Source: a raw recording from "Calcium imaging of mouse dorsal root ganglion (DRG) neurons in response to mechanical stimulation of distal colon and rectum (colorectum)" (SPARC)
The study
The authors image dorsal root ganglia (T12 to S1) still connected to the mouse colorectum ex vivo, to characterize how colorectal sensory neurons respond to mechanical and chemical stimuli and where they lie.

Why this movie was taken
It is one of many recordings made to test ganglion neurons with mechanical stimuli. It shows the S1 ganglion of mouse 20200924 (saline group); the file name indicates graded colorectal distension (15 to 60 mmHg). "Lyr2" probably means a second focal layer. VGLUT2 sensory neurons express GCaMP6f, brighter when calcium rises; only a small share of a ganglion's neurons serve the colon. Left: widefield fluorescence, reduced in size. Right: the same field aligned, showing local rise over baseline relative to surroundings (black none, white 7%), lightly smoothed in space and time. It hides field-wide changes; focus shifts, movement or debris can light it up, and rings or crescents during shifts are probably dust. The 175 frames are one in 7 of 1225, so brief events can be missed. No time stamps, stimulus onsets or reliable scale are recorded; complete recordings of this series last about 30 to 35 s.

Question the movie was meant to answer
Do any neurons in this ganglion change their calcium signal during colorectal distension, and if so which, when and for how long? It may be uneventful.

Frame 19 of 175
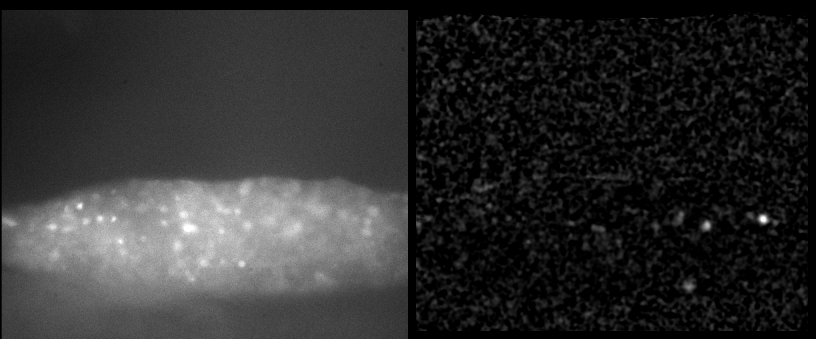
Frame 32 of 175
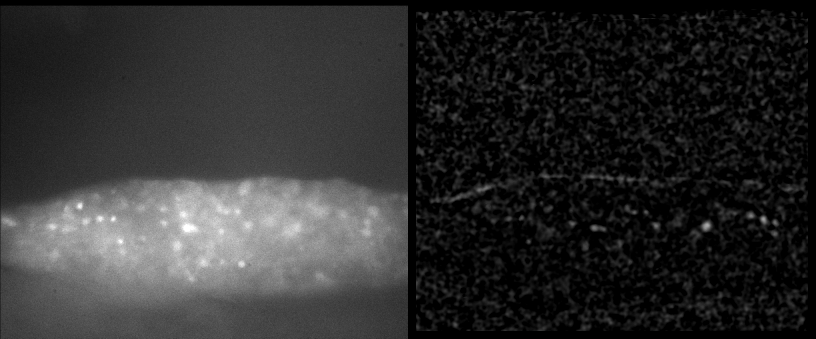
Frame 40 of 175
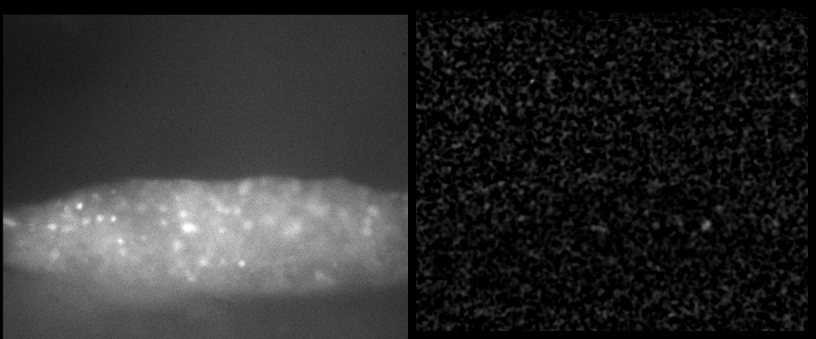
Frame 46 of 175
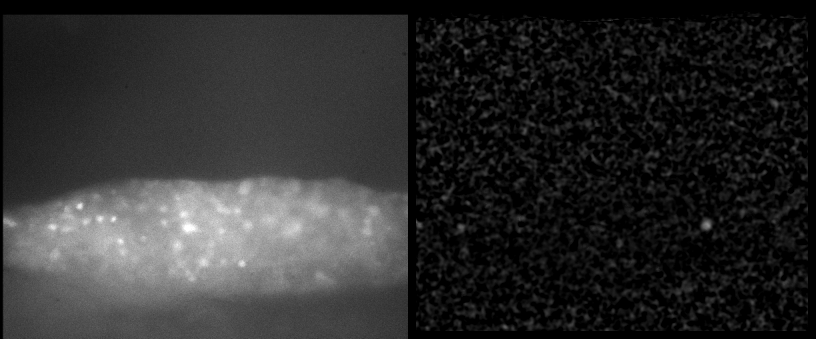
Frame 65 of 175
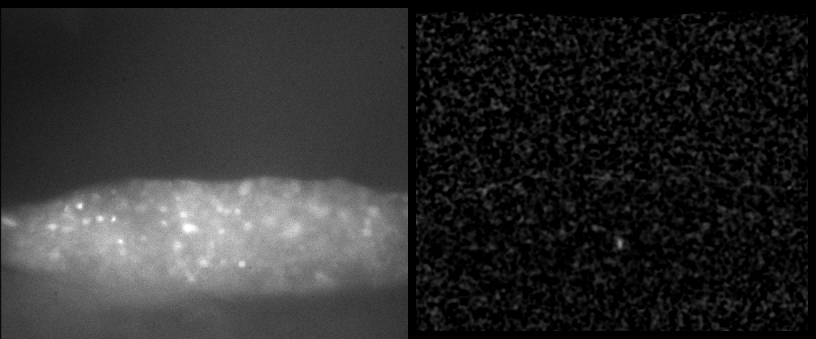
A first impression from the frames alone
Inverse recruitment: the strongest response comes at the gentlest step and is lost at stronger ones. Seen: two bouts in the first hold (up to about 13% in the notes), a smaller brief rise around frame 50 in the second, and no clear signal in the third or fourth. A simple stretch afferent should keep or increase its discharge as pressure rises. Inference: ending fatigue, inactivation of the spike generator, conduction failure under strong traction, or tuning to first filling. Defocus at larger displacements could hide part of the signal but does not easily explain decline within the first two holds. Earlier notes report the same pattern in another recording of this ganglion, which makes chance less likely.

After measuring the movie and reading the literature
Gut-ganglion cell fires early, then goes silent
In both recordings that show it, one nerve cell in a mouse ganglion lit up strongly during the first, gentlest bowel stretch, less during the second and not detectably during the two strongest, but since every recording used the same order we cannot tell whether it prefers gentle stretch, tires, or simply fires early.

No recording here changes the order of pressures or leaves the bowel unstimulated, so the cause of this pattern is untested. The pattern itself is seen in one cell, in 2 of 2 recordings that show it.

Low-threshold colorectal afferents are classed by the source group as answering all four distension pressures, high-threshold ones the upper three. Tissue displacement shows four growing holds, matching the published ascending steps. A soma near one end of the S1 ganglion is silent at first, brightens 13% in two bouts during the first hold, gives one 4.7% transient in the second, and nothing detectable later; noise is 0.6%. In Lyr3 the same soma gives two bouts of 13%, one of about 8%, then nothing. Event times differ between files and another cell responds in only one, so these are separate trials.

Could image handling produce this? I measured the deposited fluorescence, not the contrast-boosted display. One frame in seven was kept, so very brief events might be missed, but the group reports single-spike transients lasting about 1.3 s, several kept frames. The left panel was already aligned and reduced; further alignment changed nothing. When the real first-hold event was blurred and added to later holds, full and half-size versions were recovered in both movies; a quarter-size response could hide in the fourth hold. None of 951 random-site measurements in the two movies met the same criterion.

What speaks against a tidy decline: the second-hold event in Lyr3 is still about three quarters of the first-hold template. Onsets trail each step by 5-9 frames, roughly 1-2 s, which is late for a stretch receptor. The strong fourth-hold cell in this movie hardly responds in Lyr3, and a dim fading cell does not fade there, so run-to-run or focal-plane variation is large. By circular shifting, the joint chance that all onsets fall in holds 1-2 is 0.005, with that mask chosen afterwards; for any hold it is 0.05.

I favour reversible adaptation within the staircase, at about 45%. Activity locked to recording or light onset, or spontaneous bursting, stands at 28%; tuning to gentle filling at 12%; contraction-driven firing at 10%. Full-sized responses in both runs argue against permanent damage.

Three other movies gave no clean second example but are weak tests. Neither the source paper, as far as read, nor the group's survey of 791 afferents, PMC6513768, describes such a cell; a bladder preprint has a rare, constitutively active class inhibited by noxious pressure. What is left is one repeated example that threshold classes do not fit. "Inverse recruitment" claims more than that. A descending series and an unstimulated run would decide.

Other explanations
1. Activity tied to recording or light onset, or spontaneous bursting, about 28%. For: all activity lies in about the first 50 frames; onset is late; Lyr3's second bout runs through the release. Against: no onset in gaps or tail. Circular shifting: all onsets in holds 1-2, 0.086 and 0.063 (joint about 0.005, mask chosen after seeing the data); in any hold, 0.27 and 0.19 (joint about 0.05). Needs an unstimulated run; cannot be run.
2. True tuning to gentle or first filling (inverse recruitment), about 12%. For: nothing detected at the two strongest steps in 2 of 2 runs. Against: same order both times. Needs descending or random series; cannot be run.
3. Local contractions or fluid movement after first filling, about 10%. For: delayed separate bouts. Displacement shows no convincing bout-locked step; gut wall not imaged.
4. Conduction failure under traction, about 3%. No return in the released gaps; not permanent between runs.
5. Artefact of defocus, motion, bleaching or processing, about 2%. A full or half-size response would have been seen. A quarter-size response in hold 4 could be hidden.

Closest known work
Nearest opened: PMC6513768 (partly read): 791 colorectal afferents, same kind of preparation, reporter and graded 15-60 mmHg 5-s distension. Same: single-cell calcium responses to graded steps, S1 included. Differs: classified by threshold, no declining class in the passages read.
PMC7991386 (opened, partly read): same method and classes; no loss at higher steps in the parts read.
PMC13254814 (preprint, passages opened): mouse bladder units; type II plateaus during filling, and an occasional fourth class fires constitutively and is inhibited by noxious stimuli. Differs: bladder, 3-min intervals; our cell is silent at rest.
PMC3791392: opened only at search passages, off topic. PMC6288476: search result only, not opened.
Left as new: one repeated example of a cell active in the first steps and undetectable in later ones. Rapid adaptation of some gut afferents is established knowledge; I found no paper in these searches to cite for it.

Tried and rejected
Two-camera explanation for the repeat: rejected by different event times and a run-specific cell. Lyr1 as a third test: cell outside field. Defocus: rejected for full and half-size responses, not for quarter-size in hold 4. Bout-locked displacement: not convincing. Search for similar cells: most peaks are edge, debris or step artefacts; a dim cell at x=298, y=225 fades in main (6.3, 1.5, 3.7, -0.2%) and partly in Lyr1 (3.4, 1.5, 2.1, -0.6%) but goes the other way in Lyr3 (1.6, 1.0, 0.7, 4.1%), and is affected by focus. The hold-4 cell (20.6% in main) is near absent in Lyr3 (1.7%) and small in Lyr1 (2.2%), so cells in this ganglion vary between runs or focal planes, which weakens any inference from two runs.

